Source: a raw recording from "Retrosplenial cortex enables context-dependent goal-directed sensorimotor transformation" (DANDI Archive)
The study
Thirsty head-fixed mice learn to lick for water within 1 s of a 3 ms single-whisker deflection, rewarded only in one of two background noises that alternate every 20 trials; licking after a 10 ms tone is always rewarded. The study asks how context changes cortical activity flow from sensation to movement.

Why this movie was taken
It samples task sessions in calcium-indicator mice; others carry a calcium-insensitive control. Awake mouse RD049, left dorsal cortex through cleared skull, widefield; GCaMP6f in layer 2/3 excitatory neurons (line inferred), brighter meaning more population calcium. Single cells unresolved. One dF/F panel, -1.9% (black) to +4.6% (white), minus each pixel's 25th percentile; 0.15 s per frame (15 raw frames averaged), 0-29.85 s. Pixels 27.8 µm; enlarged 2x. Anterior right, lateral up, midline bottom; possibly rotated or mirrored. Approximate atlas positions (x from left, y from top, %): whisker S1 (36,42), whisker S2 (34,26), auditory (26,18), tongue/jaw S1 (61,41), tongue/jaw M1 (74,52), anterolateral motor (80,66), whisker M1/M2 (70,81), retrosplenial (43,90). Pink noise (whisker rewarded): whisker 2.9 s, first lick ~3.3 s, water; tone 23.9 s, first lick ~24.5 s, water. Other movements unlisted. No haemodynamic, motion or bleaching correction here; blood volume alters brightness. Top right corner is outside the brain and can flicker.

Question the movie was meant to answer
Does cortical fluorescence change around the whisker, tone and licks, where and when, and what happens between trials?

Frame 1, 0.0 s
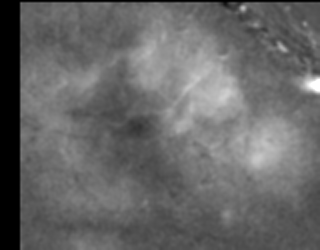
In this thirsty, awake mouse, layer 2/3 excitatory neurons across the left dorsal cortex carry GCaMP6f, so brightness mostly reports pooled calcium from spiking cells and their processes. Normally, a whisker deflection travels through brainstem and thalamus to whisker S1 and S2, and sound reaches auditory cortex. Frontal areas, including whisker motor, anterolateral motor and tongue/jaw motor cortex, help turn those signals into licking, while tongue and jaw movement feeds back to orofacial S1. Here pink noise marks the whisker as rewarded, so the deflection at 2.9 s tests whether that sensory signal is followed by activity in licking areas; the later tone tests a route rewarded in either context.

Before any listed stimulus, the cortex is already unevenly active. Fluorescence is raised over tongue/jaw S1 and the cortex lateral to it, and in a separate patch near the tongue/jaw M1–anterolateral motor border, while whisker S1 and its medial edge are comparatively dim. Paired orofacial sensory and motor activity could reflect jaw or tongue movement, or lingering activity from earlier licking, but no behaviour is listed to decide. The fine streak crossing orofacial S1 is probably a vessel, a reminder that blood volume contributes, and one frame cannot show whether activity is rising or falling.

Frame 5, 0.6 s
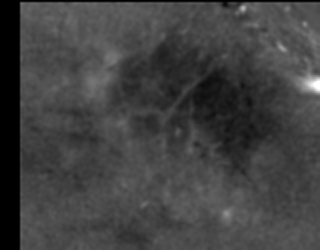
Spontaneous activity in the orofacial network breaks up and subsides within 0.6 s, well before any listed stimulus. The raised signal over tongue/jaw S1 and its lateral neighbours falls mostly within the first 0.15 s. Activity then briefly reappears at about 0.3 s just medial and posterior to tongue/jaw S1, perhaps in limb S1, while the tongue/jaw M1–anterolateral motor patch strengthens again. That frontal patch contracts to a small focus by 0.45 s and has nearly gone by 0.6 s. This fits short bursts in linked sensorimotor areas, possibly accompanying a brief unlisted movement, with calcium clearing as firing drops; it is not one smooth travelling wave.

Orofacial S1 and adjoining frontal cortex now lie among the dimmest regions. Reduced firing probably contributes, since GCaMP6f can fade this quickly, but a delayed blood-volume rise could deepen the late dip. The streak remains visible as the surrounding tissue dims, consistent with a vessel.

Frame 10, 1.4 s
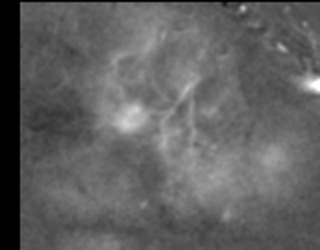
Orofacial S1 and anterolateral motor cortex rebound together before any listed stimulus, then activity shifts toward whisker cortex. Within one 0.15 s step after 0.6 s, patches appear at the anterior edge of tongue/jaw S1 and in anterolateral motor cortex. Such a quick reversal favours calcium and makes slow blood volume a less likely main cause of the earlier dip. Both patches weaken by 1.2 s, and the sampling cannot show which area led.

As they fade, a compact focus grows at the medial edge of whisker S1, faint at 1.05 s and strong by 1.4 s, while cortex lateral to it recovers from its dip. Frontal cortex just lateral to whisker M1/M2 rises more diffusely, and a weaker anterolateral motor focus returns. Self-generated whisking, contact or spontaneous sensorimotor activity could explain this; no listed deflection does. The branching vessels also stand out more, probably through changed blood volume or slight brain motion.

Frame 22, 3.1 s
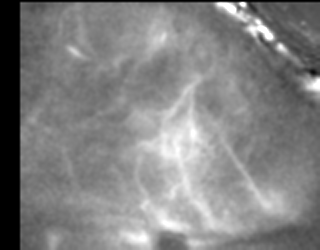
The whisker deflection at 2.9 s is followed by a widespread cortical change that coincides with the start of the licking response. Before it, the earlier whisker S1 focus decays over roughly 0.8 s and the frontal signal fades by 2.0 s. A weak patch medial to tongue/jaw S1, probably limb S1, comes and goes around 2.2–2.5 s, leaving fairly quiet cortex.

By 3.1 s most of the dorsal cortex has brightened, most strongly around that probable limb S1 region, with another focus in anterior medial frontal cortex. Whisker S1 rises only modestly. In the first 0.15 s frame that lies wholly after the deflection it gains about 0.8 percentage points, no more than limb S1 or medial cortex, so no whisker-specific response stands out. Averaging over 0.15 s would dilute a brief response rather than skip it; in another mouse of this study, a deflection without licking left clear S1 and S2 patches at the same sampling. With the first lick near 3.3 s, broad recruitment by arousal, posture and movement preparation is plausible.

Vessels, midline and the brain's edge change together from 3.0 s, so the mouse is probably already moving before its first recorded lick. Medial and anterior frontal brightening also appears around licking in a calcium-insensitive mouse, so displacement or blood probably produces much of it here. The focal limb S1 rise has no counterpart in that control.

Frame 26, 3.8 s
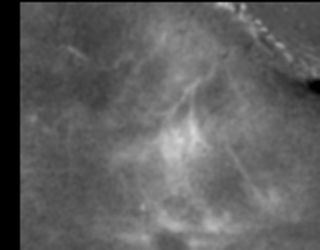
Cortical activity peaks around the first lick, near 3.3 s, then subsides unevenly while the probable limb S1 focus stays raised. That region brightens most at 3.3 s, to over 4% above baseline, as anterior medial frontal cortex and a strip near the midline also strengthen. Tongue/jaw S1 and its lateral neighbours rise more modestly and remain raised at 3.5 s, as expected if tongue and jaw feedback joins the motor activity, though the sampling cannot order command and feedback. Strong limb S1 recruitment suggests that the mouse also braced or shifted its forepaws, but neither is listed. The midline and anterior medial signals are less secure, because positive signals arise there in calcium-insensitive mice too, both in this dataset and in a related whisker task (PMC8285666).

From 3.5 s posterior lateral cortex, including parts of whisker S1 and S2, dims first and soon nears its baseline, so sustained activity is not evident there. By 3.8 s the frontal and midline patches have weakened too. Falling calcium probably explains part of this, but vessels fade in parallel, the brain's edge changes again, and posterior lateral cortex also dims just before licking in the calcium-insensitive mouse, so motion and blood volume contribute.

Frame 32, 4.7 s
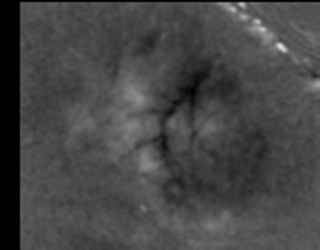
The movement-related activity flares once more and then gives way to a probable blood-flow response. Probable limb S1 brightens again through about 4.1 s, concentrating on its anterolateral side beside tongue/jaw S1. Continued licking or forepaw adjustment could drive this, though neither is listed. This local signal falls sharply by 4.3 s, as expected if calcium clears when firing drops. Medial cortex brightens and fades alongside it, but the midline does the same around licks in a calcium-insensitive mouse, so displacement is the likelier source there.

Patches in and medial to whisker S1 instead stand out around 4.5 s, too late for the direct response to the 2.9 s deflection; whisking during the licking bout is one possibility.

Tongue/jaw S1 starts dimming at 4.1 s, followed by frontal motor cortex. From 4.3 s a branching vessel darkens, sharply outlined by 4.7 s. This probably reflects arterial dilation following earlier activity, as more haemoglobin absorbs light. A similar vessel tree darkens about 1–2 s after the first lick in the calcium-insensitive mouse, together with the tissue around it. The surrounding dimming here therefore cannot be read simply as neuronal suppression.

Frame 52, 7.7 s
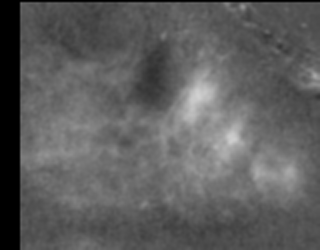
The probable blood-flow response peaks and clears, and the cortex returns to brief bursts with no listed stimulus. By 5.1 s, about 2 s after the early movement-related activity, the branching vessels are at their darkest and the dimming reaches posteriorly through whisker S1. They are much thinner by 5.7 s and hardly visible by 6.6 s, a timing that fits transient arterial dilation. Around 5.5–5.7 s, patches in probable limb S1 and along the medial edge of whisker S1 brighten briefly. Both areas dim again at 5.9 s, and whisker S1 recovers within the next 0.15 s. The brain's edge hardly changes, so a short pause in firing is likelier than another vascular cycle.

At 6.6 s a broad patch lateral to tongue/jaw S1 and another in anterolateral motor cortex brighten together. By 7.2 s orofacial S1 and tongue/jaw M1 are dark while posterior and medial frontal cortex are bright; by 7.7 s tongue/jaw S1, tongue/jaw M1 and anterolateral motor cortex all light up. The brain's edge is fairly stable and the vessels stay faint, so calcium is the likelier main source. Unlisted mouth movements or spontaneous coupling could drive this orofacial coactivation, which resembles the pre-stimulus bursts.

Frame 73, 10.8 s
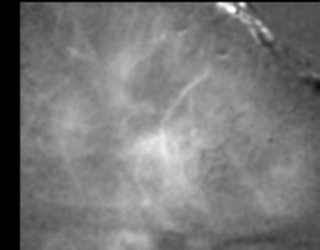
Activity alternates between neighbouring body maps, then a slower rise spreads across the cortex, all without a listed stimulus. By 8.1 s the orofacial burst has faded, and the medial edge of whisker S1 and probable limb S1 are active while whisker M1/M2 is dim. By 8.7 s this reverses: tongue/jaw S1 and a band toward anterolateral motor cortex are brighter, sharply bordering dim limb and whisker S1. Such fast, map-like switching favours calcium, perhaps following successive unlisted movements.

From about 9.3 s the branching vessels brighten as the tissue slowly brightens, reaching posterior cortex by 10.2 s. This is the opposite of their darkening near 5 s, so arteries are probably narrowing and absorbing less light, which inflates the rise. By 10.8 s probable limb S1 and adjoining medial cortex strengthen as the brain's edge shifts abruptly. A forelimb or postural movement is likely. The resemblance to 3.1 s suggests that much of that earlier pattern also reflected movement rather than the whisker itself.

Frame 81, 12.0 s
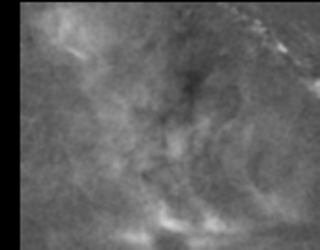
Probable limb S1 fires a strong burst lasting about 0.9 s with no listed stimulus, supporting the idea that the mouse moved its limbs or adjusted its posture. At 10.9 s this region reaches the top of the display range as medial and anterior frontal cortex brighten more weakly. The wider rise then fades by 11.4 s while limb S1 stays active. The brain's edge reverses its contrast by 11.6 s, so a persistent limb S1 signal is unlikely to be mainly brain displacement. Its brightest part is more posteromedial at 11.3 s and anterolateral by 11.4–11.6 s, perhaps because hindlimb and forelimb maps contribute in turn.

The limb S1 signal halves by 11.8 s, when it is still the strongest patch, and is almost quiet at 12.0 s, consistent with firing stopping and calcium clearing. Cortex just lateral to tongue/jaw S1 darkens meanwhile, through reduced firing, early vessel dilation or both. A patch posterolateral to auditory cortex's approximate position brightens by 12.0 s, although no tone is listed; midline patches sharpen too, but motion could contribute there.

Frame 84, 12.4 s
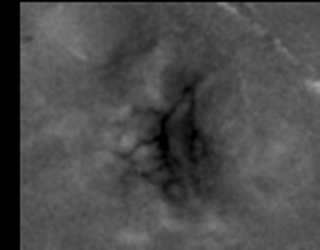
The burst in probable limb S1 is now probably followed by a local blood-flow response. From 12.2 s a branching vessel tree darkens through the region that had just fired, extending toward orofacial S1 and the medial edge of whisker S1, and the tissue between its branches dims too. The tree is clear about 1.5 s after the burst peaked. In other awake mice, limb-cortex arterioles start dilating about 0.6 s after running begins (PMC7556878), as active neurons signal vessel walls to relax, so the lag is plausible. The match with the burst's territory supports genuine firing in limb S1, although the same branches darkened after the whisker trial, so arterial layout also shapes the pattern. The abrupt deepening at 12.4 s is fast for dilation alone; falling calcium or slight brain motion, since the brain's edge changes again, may add to it.

A compact focus at the medial edge of whisker S1 brightens by 12.2 s and largely fades by 12.4 s, more like brief calcium activity, perhaps from whisking. The posterolateral and midline patches weaken in parallel. A dark band appearing anterior to the auditory area could be reduced firing, blood or motion.

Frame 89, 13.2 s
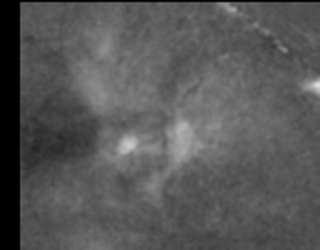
The blood-flow response to the earlier limb S1 burst peaks and then gives way to new firing in the same territory. The branching vessels and surrounding tissue are darkest around 12.8 s, about 1.9 s after the burst peaked, which strengthens the neurovascular reading. The vessel tree then thins by 12.9 s and is faint by 13.1 s. Arterial tone rarely recovers that fast, so rising tissue calcium probably offsets much of the absorption. Tongue/jaw S1 brightens from 12.8 s, and the rise spreads weakly into frontal cortex.

Within the next 0.15 s, a compact focus at the medial edge of whisker S1 and a larger patch in probable limb S1 light up together. The brain's edge hardly changes, favouring calcium, perhaps from an unlisted whisker and limb movement. A band posterolateral to whisker S1 also brightens. Posterior cortex, probably visual, stays dark with a sharp border and little vessel pattern, so reduced firing may contribute alongside blood volume.

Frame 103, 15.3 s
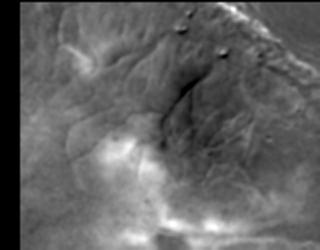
The mouse has probably made a larger unlisted movement, in which sensorimotor activity spreads and then settles posteromedially. By 13.5 s the whisker S1 and limb S1 foci weaken as tongue/jaw S1 and its lateral neighbours brighten. By 14.0 s most of the dorsal cortex has risen, including medial frontal cortex, before lateral and then frontal areas dim. The brain's edge and fine vessels change abruptly, so displacement inflates this rise. The intense midline patches persist beside large vessels and may be mainly displacement or blood rather than firing.

The focus at the medial edge of whisker S1 never quite disappears. It strengthens again from about 14.3 s, patches medial to it join by 14.6 s, and both brighten sharply by 15.3 s, probably as whisker and hindlimb or trunk maps fire together.

Orofacial S1 and adjoining frontal cortex instead darken around a branching vessel, about 1.8 s after the orofacial rise, consistent with arterial dilation. Paired bright and dark vessel borders show that motion exaggerates the final contrast.

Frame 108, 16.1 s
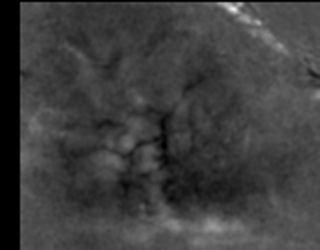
The whisker and probable hindlimb or trunk activity dies down, and a blood-flow response probably takes over the same territory. The medial focus peaks at 15.5 s while the one at the edge of whisker S1 is already weakening. Both then decay, apart from a brief flicker beside whisker S1 at 15.9 s, as expected when firing falls and calcium clears.

The vessel branch over orofacial S1 thins while branches around limb S1 and into whisker S1 darken, leaving paler islands of tissue between them. This shift roughly follows the earlier spread of activity from orofacial toward whisker and limb maps, so dilation probably tracks where neurons fired one to two seconds before.

Fine vessel relief disappears by 15.8 s, suggesting that the brain is settling. The abrupt dimming at 16.1 s includes the midline patches and brain's edge, so motion probably contributes, and the dark cortex between limb S1 and whisker M1/M2 need not be silenced.

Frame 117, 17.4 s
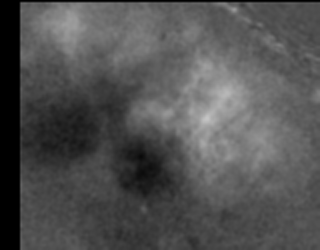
Limb and whisker cortex fall into a deep trough while the orofacial network fires again, without a listed stimulus. From 16.2 s the dimming spreads beyond the vessels, and by 16.5 s much of limb S1 and the medial and posterior edge of whisker S1 lies at or below the bottom of the display range, so its true depth and evenness are hidden. It follows the medial burst by about 1 s, so dilation probably contributes. Whisker S1 nevertheless returns to baseline by 17.1 s, dips again at 17.3 s with no brain movement to explain it, and starts recovering. Such a fast reversal suggests that brief drops in firing add to the slower vascular change.

As the trough deepens, cortex lateral to tongue/jaw S1 and a focus near the tongue/jaw M1–anterolateral motor border brighten together. Activity broadens between them, then by 17.4 s is strongest in tongue/jaw S1, as in the earlier orofacial bursts, perhaps with mouth movement. A patch posterior to auditory cortex also strengthens, without a tone. Probable hindlimb or trunk S1 stays dark throughout, and posterior, probably visual cortex darkens again after a partial recovery, so the trough lifts unevenly.

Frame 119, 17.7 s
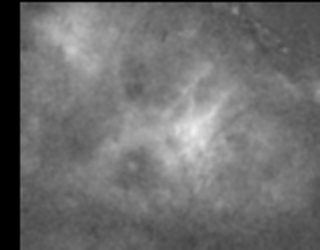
Limb, trunk and posterior cortex rapidly emerge from their trough as orofacial activity moves into neighbouring limb S1. The dark areas in probable hindlimb or trunk S1 and in posterior, probably visual cortex fill in over two 0.15 s steps, leaving only shallow dips. Arteries rarely constrict that fast, so returning calcium is the likelier main cause, supporting the view that the trough included a brief drop in firing.

Cortex lateral to tongue/jaw S1 fades while the strongest signal shifts to its medial edge, probably reaching forelimb S1, and a weaker band extends toward the medial edge of whisker S1. This could follow a mouth movement joined by a forepaw movement, though neither is listed. Anterolateral frontal cortex does not strengthen in parallel. The patch behind auditory cortex also brightens and extends anteromedially, with no tone.

The brain's edge shifts only slightly, far less than around the whisker trial, so displacement adds little to the brightest point. The streaks through it follow the artery branches, which now look paler than the tissue beside them, so falling blood volume may add some brightness.

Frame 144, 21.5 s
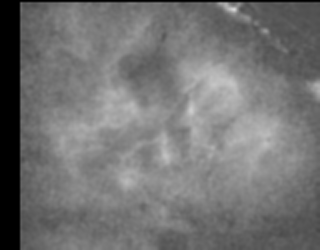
Limb cortex falls quiet after its burst, a slower rise spreads across the cortex, and whisker S2 then fires a strong burst at 20.4 s with no listed stimulus. At 18.3 s a sharply bounded oval in probable forelimb S1 and a larger patch in hindlimb or trunk S1 are dark, while orofacial S1 and tongue/jaw M1 are bright. The match to body maps favours locally reduced firing, although artery branches run along the oval's sides and sharpen its outline.

From 18.9 s the branching vessels brighten around the dark oval, and by 20.3 s most of the cortex has risen. As near 10 s, arterial constriction probably inflates this; the brain's edge stays almost still.

The S2 focus then jumps from about 3% to over 4.5% in one 0.15 s step, with arms reaching laterally and along the medial side toward orofacial cortex, and fades over the next 0.3 s. Its speed, small size and stable surroundings favour calcium, perhaps from whisker contact.

A focus in limb S1 flares by 20.9 s, then shrinks. By 21.5 s cortex between whisker S2 and orofacial S1 is dark, where a focus shone at 19.5 s, while orofacial S1 and frontal motor areas are active again, before the tone.

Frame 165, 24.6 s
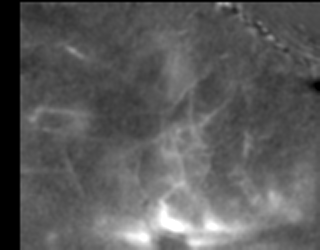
The tone at 23.9 s is followed by probable auditory and frontal activity, then by a movement-dominated pattern that starts before the first lick near 24.5 s. Beforehand, orofacial and frontal activity collapses by 21.9 s while limb S1 stays active and a patch behind whisker S1, probably in visual cortex, is raised until about 22.4 s. The trough between whisker S2 and orofacial S1 deepens at 22.5 s, then fills by 23.1 s, so a brief firing drop probably contributed. By 23.6 s limb S1 is raised beside dim frontal cortex.

Cortex lateral to orofacial S1 starts brightening at 23.7 s, before the tone, so the sound did not start that burst. At 24.0 s a patch at or just behind auditory cortex brightens with a focus beside anterolateral motor cortex. Both follow the tone, which fits sound reaching licking areas, but similar auditory-side patches arose without a tone, and the brain's edge brightens too.

From 24.2 s the midline, medial frontal cortex and limb S1 rise together, and limb S1 peaks at 24.3 s, about 0.2 s before the recorded lick. The saturated midline and sharp vessel outlines indicate strong displacement, so lick-related firing cannot be separated there. By 24.6 s limb S1 is fading and orofacial S1 is largely dim, unlike at the first lick after the whisker.

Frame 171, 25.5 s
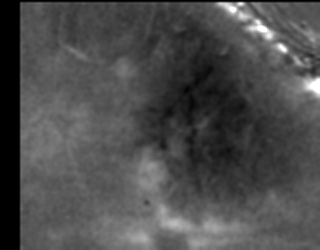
Limb S1 fires again after the first lick, then orofacial and frontal cortex drop into a deep trough. By 24.9 s tissue in probable forelimb and hindlimb or trunk S1 fills in between the vessels while the midline patches weaken, so calcium probably drives this rise, perhaps from bracing or forepaw movement. A posterior, probably visual, patch also fills in, then becomes diffuse. The forelimb side fades after 25.2 s, leaving a compact hindlimb or trunk focus at 25.5 s.

Tongue/jaw S1 and the adjoining motor areas darken mainly from 25.2 to 25.5 s, when the branching vessels turn dark. Orofacial dimming also began about 0.8 s after the first lick in the whisker trial, so arterial dilation after reward-related movement or arousal is plausible. Reduced firing may contribute, but the steepness of the fall does not show it, because orofacial cortex in a calcium-insensitive mouse dims at least as steeply after licking. Vessel relief and the bright brain edge show displacement, and no lick after the first is listed, so this trough does not show whether licking has stopped.

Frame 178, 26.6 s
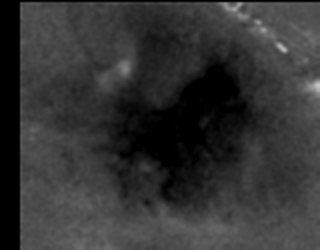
Hindlimb or trunk S1 probably fires a second burst, inside a deepening blood-flow response to the lick period. Its compact focus fades through 25.8 s, flares by 26.1 s and is nearly gone by 26.6 s. This rapid local pulse amid dimming tissue favours calcium, perhaps from a hindlimb or postural movement. Patches posterolateral to auditory cortex brighten with it, again without a tone. A small focus just behind and medial to whisker S2 outlasts them, and by 26.6 s the strongest signal is at the anterior side of S2, possibly from whisking.

The branching vessels darken strongly by 25.8 s, while the midline patches and much of the brain-edge signal subside by 26.1 s. Displacement therefore drove much of the midline signal but cannot readily explain the persistent vessel darkening. The timing, 1–2 s after the first lick, fits arterial dilation, as after the whisker trial. Between 26.4 and 26.6 s darkness abruptly fills the tissue across orofacial S1, limb S1 and the medial edge of whisker S1. Reduced firing may contribute, although blood alone can dim calcium-insensitive cortex almost as fast, and clipping hides the true depth.

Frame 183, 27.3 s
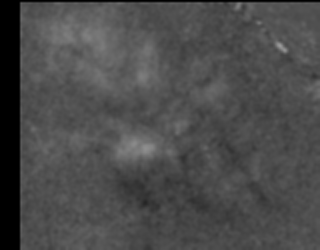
The orofacial network leads the cortex out of its trough, and cortex between whisker S1 and limb S1 follows. Tissue between the vessels lightens slightly within 0.15 s of 26.6 s while the branches stay dark. That is what a brief drop in firing on top of longer arterial dilation would look like, but both had been at the floor of the display range, so the separation is only suggestive. Tongue/jaw S1 regains signal from 26.9 s, and by 27.2 s it and the cortex lateral to it are raised while limb S1 remains dark, the same staggered order as at 17.4 s. Unlisted mouth movement or spontaneous activity could drive it.

Limb S1 then mostly fills in by 27.3 s, as a small focus where the medial edge of whisker S1 meets limb or trunk S1 grows into the strongest patch, perhaps through whisking or a limb movement. Patches around and posterior to auditory cortex rise too, without a new tone. The S2 focus has gone. Hindlimb or trunk S1 stays slightly dim. The vessels vanish too abruptly in that last step for arterial constriction alone; the brain's edge also changes, so motion probably contributes.

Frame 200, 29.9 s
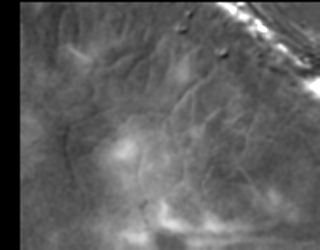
Activity passes between body maps again, ending in a limb S1 burst and a probable unlisted movement. By 27.8 s tongue/jaw S1 fires, joined by a band to the medial edge of whisker S1. As this weakens, posterior, probably visual, cortex brightens through 28.2–28.5 s, then fades. At 28.9 s a focus at the posterolateral side of tongue/jaw S1 borders a dark oval in probable forelimb S1, like that at 18.3 s and again favouring locally reduced firing.

Limb S1, probably its hindlimb or trunk part, then fires strongly by 29.4 s, with weaker foci in whisker cortex. The brain's edge has stayed fairly stable since 27.8 s, so calcium is the likelier source. By 29.9 s that burst is more diffuse, while the focus at the medial edge of whisker S1 has enlarged, perhaps through whisking. The saturated edge and midline and sharp vessel relief now show displacement. The same pattern near licks therefore cannot be assigned to the task alone.

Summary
In this awake mouse, layer 2/3 excitatory populations fire in brief bursts that move between body maps, and slower blood-flow changes overlie them. Activity was already present before any listed stimulus: orofacial S1 and frontal motor cortex were raised at 0 s, and a focus at the medial edge of whisker S1 appeared by 1.4 s. After the whisker deflection (2.9 s) and around the first lick (~3.3 s), most of the cortex brightened, led by probable limb S1. Branching vessels then darkened, most at about 5 s, probably through arterial dilation. Between trials, orofacial, limb and whisker maps burst repeatedly, including a strong limb S1 burst at 10.9–11.7 s followed by vessel darkening near 12.8 s, and a sharp whisker S2 burst at 20.4 s. After the tone (23.9 s), auditory-side and frontal patches appeared briefly at 24.0 s. Limb and medial signal with strong displacement then rose from 24.2 s, before the first lick (~24.5 s), followed by an orofacial trough and vessel darkening. Bursts had resumed by 27 s.

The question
Partly. Fluorescence changes around both trials. The 3.1–3.3 s frames show a widespread rise, strongest in probable limb S1, with only a modest, unselective rise in whisker S1. The 24.0 s frame shows probable auditory and frontal activity, while a patch lateral to orofacial S1 had started before the tone. Limb and medial signal peaks at 24.3 s. In both trials the brain moves before the first recorded lick. Midline and medial frontal brightening also occurs around licking in a calcium-insensitive mouse, so it need not be calcium; the focal limb S1 rise is absent there. Dimming and dark vessels follow at 4.3–5.3 and 25.5–26.6 s, as in that control. Between trials, bursts with similar features recur (7.7, 10.9, 13.2, 17.4 s), so the stimuli did not necessarily cause the trial patterns. Displacement, blood volume, 0.15 s averaging and one trial of each kind prevent separating sensation, movement and reward. With only one noise context, context effects cannot be judged.

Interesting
1. Orofacial S1 is active beside sharply bounded dark limb S1 at 8.7, 18.3 and 28.9 s. Neighbouring maps may suppress one another, or movements may simply alternate; artery branches also sharpen the dark oval's outline. I am moderately confident in the pattern but not in inhibition. Haemodynamic correction, face and paw video and interneuron imaging would test this.

2. Vessels darken 1–2 s after bursts or licks (4.7–5.1, 12.4–12.8, 25.8 s) and brighten near 10 and 20 s. The darkening matches the territory that had fired well after the limb burst at 10.9 s, but poorly after the two licks, and the same branches darken each time. This suggests dilation that is partly local and partly set by arterial layout. I am fairly confident about dilation, which the calcium-insensitive control also shows, and less so about constriction. Simultaneous reflectance imaging of haemoglobin would test it.

3. A compact focus at the medial edge of whisker S1 returns to the same spot at 12.2, 13.2 and 15.3 s and close by at 29.1–29.9 s, without a listed deflection. The foci at 1.4 and 27.3 s lie about 0.5 mm or more away and are probably different sites. It could mark a repeatedly used whisker representation or neighbouring trunk or limb cortex. I am confident that it recurs, but not of its identity. Sensory mapping with whisker and body video would identify it.

